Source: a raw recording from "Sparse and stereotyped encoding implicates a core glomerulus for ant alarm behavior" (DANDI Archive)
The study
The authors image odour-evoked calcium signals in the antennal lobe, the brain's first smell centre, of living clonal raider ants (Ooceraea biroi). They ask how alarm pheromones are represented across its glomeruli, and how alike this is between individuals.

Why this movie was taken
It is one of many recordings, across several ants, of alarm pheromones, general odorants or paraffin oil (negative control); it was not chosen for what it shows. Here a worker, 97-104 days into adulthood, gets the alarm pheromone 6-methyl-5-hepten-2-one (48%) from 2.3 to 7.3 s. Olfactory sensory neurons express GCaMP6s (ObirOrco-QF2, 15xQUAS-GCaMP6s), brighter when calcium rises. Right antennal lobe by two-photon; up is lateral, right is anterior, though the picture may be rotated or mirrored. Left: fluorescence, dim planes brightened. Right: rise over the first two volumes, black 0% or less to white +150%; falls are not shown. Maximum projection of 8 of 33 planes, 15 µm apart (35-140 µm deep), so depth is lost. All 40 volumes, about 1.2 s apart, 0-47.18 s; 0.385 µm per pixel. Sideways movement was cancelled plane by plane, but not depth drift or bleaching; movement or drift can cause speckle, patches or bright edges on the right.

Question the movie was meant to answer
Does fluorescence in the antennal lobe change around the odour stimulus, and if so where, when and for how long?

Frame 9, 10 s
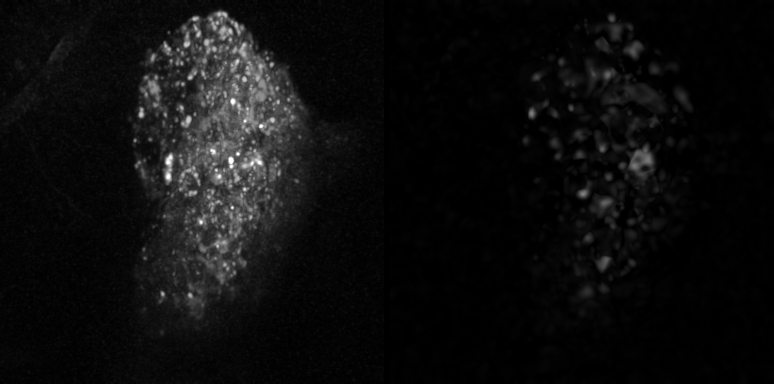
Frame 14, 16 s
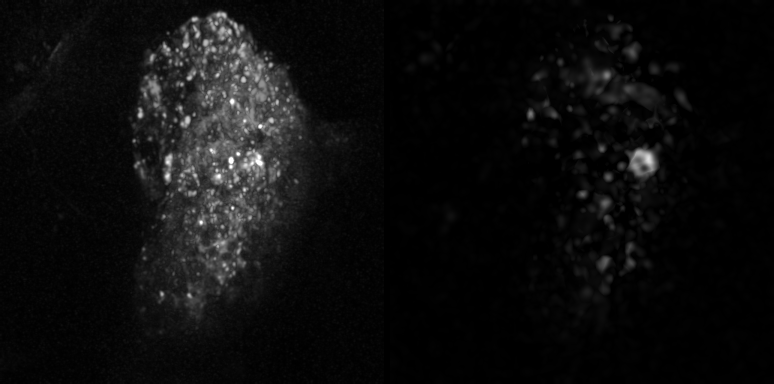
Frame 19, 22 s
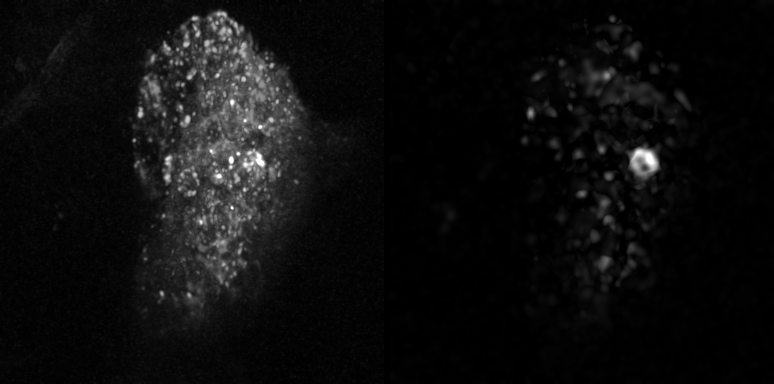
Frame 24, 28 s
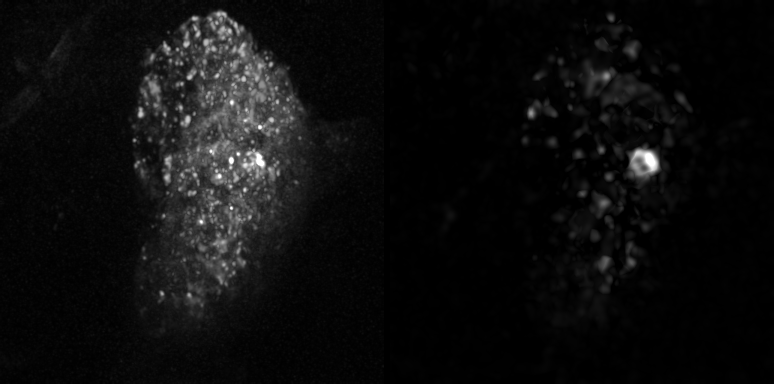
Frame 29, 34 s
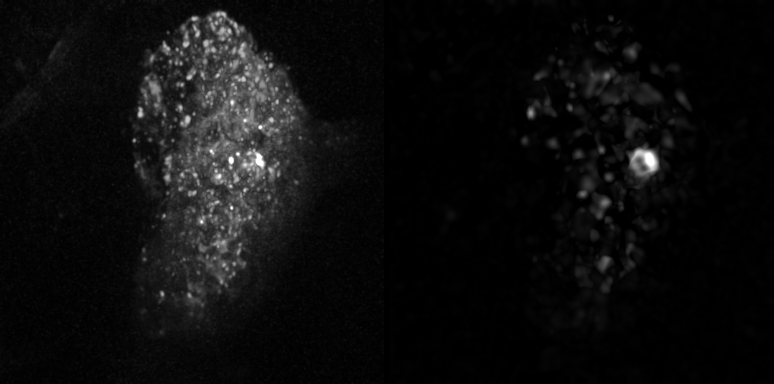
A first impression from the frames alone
One glomerulus-sized site answers late, ramps for about 20 s and stays high long after the odour. Seen: by the notes' measurements the patch rises from about +17% at 8 s to +31% at 10 s, +64% at 16 s, +89% at 22 s and nearly +100% at 27 s. It is still near +90% at 37-38 s, although the odour nominally ended at 7.3 s. Known: GCaMP6s decay takes seconds, so indicator kinetics alone do not give a continuing climb. Inference: candidates are a tonic receptor class, odour held at the sensilla, slow recovery from block of the neurons by a strong stimulus, easing presynaptic inhibition, or calcium release from internal stores. The repeat recording cited in the notes peaks at a similar time, which argues against a one-off drift. The published study may already describe such slow kinetics.

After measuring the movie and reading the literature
One smell-centre site keeps brightening after odour ends
In one ant given a 5-second puff of an alarm odour, a single ring-shaped spot in the brain's first smell centre brightened for about 20 seconds and stayed bright long afterwards, and did so again in a second recording of the same ant (2 of 2) where it later faded; two other ants did not clearly show it, and whether lingering odour or the nerve cells cause the slowness was not tested.

Two limits first. No paraffin-oil trial and no odour measurement at the antenna could be had, so the cause of the slowness is untested. And the finding stands on one ant.

A worker received a 5 s puff of 6-methyl-5-hepten-2-one while calcium was imaged in its olfactory sensory axons. A ring about 8.8 µm across reads 18% at 8.5 s, 34% at 9.7 s, 73% at 15.7 s, 100% at 21.8 s, about 112% at 26.6 s and still 103% at 37.5 s. Raw left-panel fluorescence there rises 49%; none of 87 other boxes exceeds 11%. The first reader's observation holds.

Could the processing make it? The picture is a maximum over planes 15 µm apart, against two baseline volumes taken before the tissue stepped. A structure sliding into a plane would brighten, and drift components fit 93% of the ramp in this movie. The early 11% is probably that step. The same ant's second recording argues against this for the rest. The ring reappears within 2 px (r = 0.96-0.97), is silent at 7.3 s, peaks at 72% at 32.7 s, first falls below half at 54 s and is near baseline at 141 s. Frames with similar tissue patterns read 65% and 5%, and the fall exceeds all 84 other boxes. Against this, drift still fits 78% of that trace, and drift-like rises of up to 57% occur elsewhere in it. I judge real calcium about 85% likely: 2 of 2 recordings, 1 ant, 0 of 2 other ants clearly matched.

Why so slow? Late onset is partly ordinary: a related paper from the laboratory uses frames 9-14 as the peak. Another ant's slow response to propionic acid (peak 19.4 s) hints at a shared cause such as lingering odour. Another ant given the same odour has a site peaking at 6 s, which argues that delivery is not always slow. In this ant a nearby ring answered isopropanol quickly, but its match is no better than chance look-alikes, so it cannot show that this glomerulus can be fast. Lingering odour leads, receptor-neuron kinetics follow, both inferred.

The source paper could not be opened, so it may already plot this trace. The nearest opened paper, from the same laboratory, reports slower decline in one alarm glomerulus to 3-hexanone; Camponotus and Drosophila show responses outlasting odour by seconds. What is left as new is the length of this climb to this odorant, in one ant. It is a further case of a known kind.

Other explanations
1. Depth drift, or the projection and baseline choice, alone (about 10%). FOR: planes used are 15 µm apart, wider than the site, so a static structure could slide into view; dF/F is the largest across planes over two volumes; drift parallels the ramp (R2 0.93). AGAINST: rise and fall at matched tissue pattern in the repeat, no other box comparable, and the left panel shows it without dF/F. Drift likely explains the first 11%.
2. Odour delivery tail or late arrival (about 50% as cause of slowness). FOR: a related paper from the same laboratory describes a 3 s delay, takes frames 1-5 as baseline and frames 9-14 as peak; propionic acid in another ant is also slow, half-peak 9.7 s, peak 19.4 s. AGAINST: with the same odour another ant's site peaks at 6 s and is mostly gone by 15 s, though that movie is displaced at frame 3; a weak neighbour in the main movie peaks at 24% at 10.9 s and falls by 17-20 s.
3. Receptor-neuron kinetics for this odorant (about 30%). FOR: a nearby ring answers isopropanol quickly in the same ant (34-39% at 6-8.5 s, 11-12% by 13.3 s). AGAINST: it lies about 11 px (4 µm) from the expected place after alignment, and its template match of 0.80 is not distinctive: unrelated spots reach 0.83 in that movie and 0.80-0.91 in other ants. It may be another glomerulus.
4. GCaMP6s decay alone: cannot make a rise about 15-20 s after odour end (established knowledge), though it adds seconds.
5. Presynaptic disinhibition or internal calcium stores (about 10%): untested.

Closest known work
Nearest opened: PMC11265976, same laboratory, transgenic line and method. Same: single glomeruli differ in time course; in 60-day ants the PGb response to 3-hexanone declines more slowly. Differs: another odorant, and the text describes no 20 s ramp; figures not seen. What is left as new is only the slow climb to this odorant at one site, in one ant.
PMC2841603 (opened): Camponotus fellah projection neurons. Same: some responses peak after odour offset, most return over several seconds, some have a prolonged tonic part. Differs: second-order cells, 1 s odour, peaks much earlier.
PMC4994068 (opened): Drosophila receptor neurons. Same: strong odour gives post-pulse firing and prolonged presynaptic calcium, trimmed by GABA receptors. Differs: over a few seconds, other insect and odour.
PMC3499765 (not opened, abstract opening only): receptor type shapes Drosophila OSN dynamics.
PMC9941220 (searched inside, no passage matched): clonal raider ant alarm pheromone.
PMC10334690 (could not be opened): the source paper.

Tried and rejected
- Drift regression in the main movie: drift components fit 93% of the site (78% in the repeat), so it cannot separate drift from calcium there.
- Clipping as the cause of the plateau: unclipped left-panel spots also level off.
- The isopropanol ring as the same glomerulus with fast kinetics: weakened. Its match of 0.80 is no better than unrelated spots (0.83 in that movie, up to 0.91 in other movies), and it is 4 µm off.
- Isopropanol as a clean negative: rejected, since tissue there matches the main movie poorly (about 0.5 whole-image, 0.62 local).
- Ring in the two other ants: best template matches 0.84 and 0.80, not distinctive; the 0.84 is that ant's fast site.
- Weak fast sites as a clock for odour arrival: few, some tied to the frame-3 displacement.
- Literature searches (10, 14, 17, 23, 24, 26-28, 30, 35): no 20 s ramp in ant sensory neurons found.

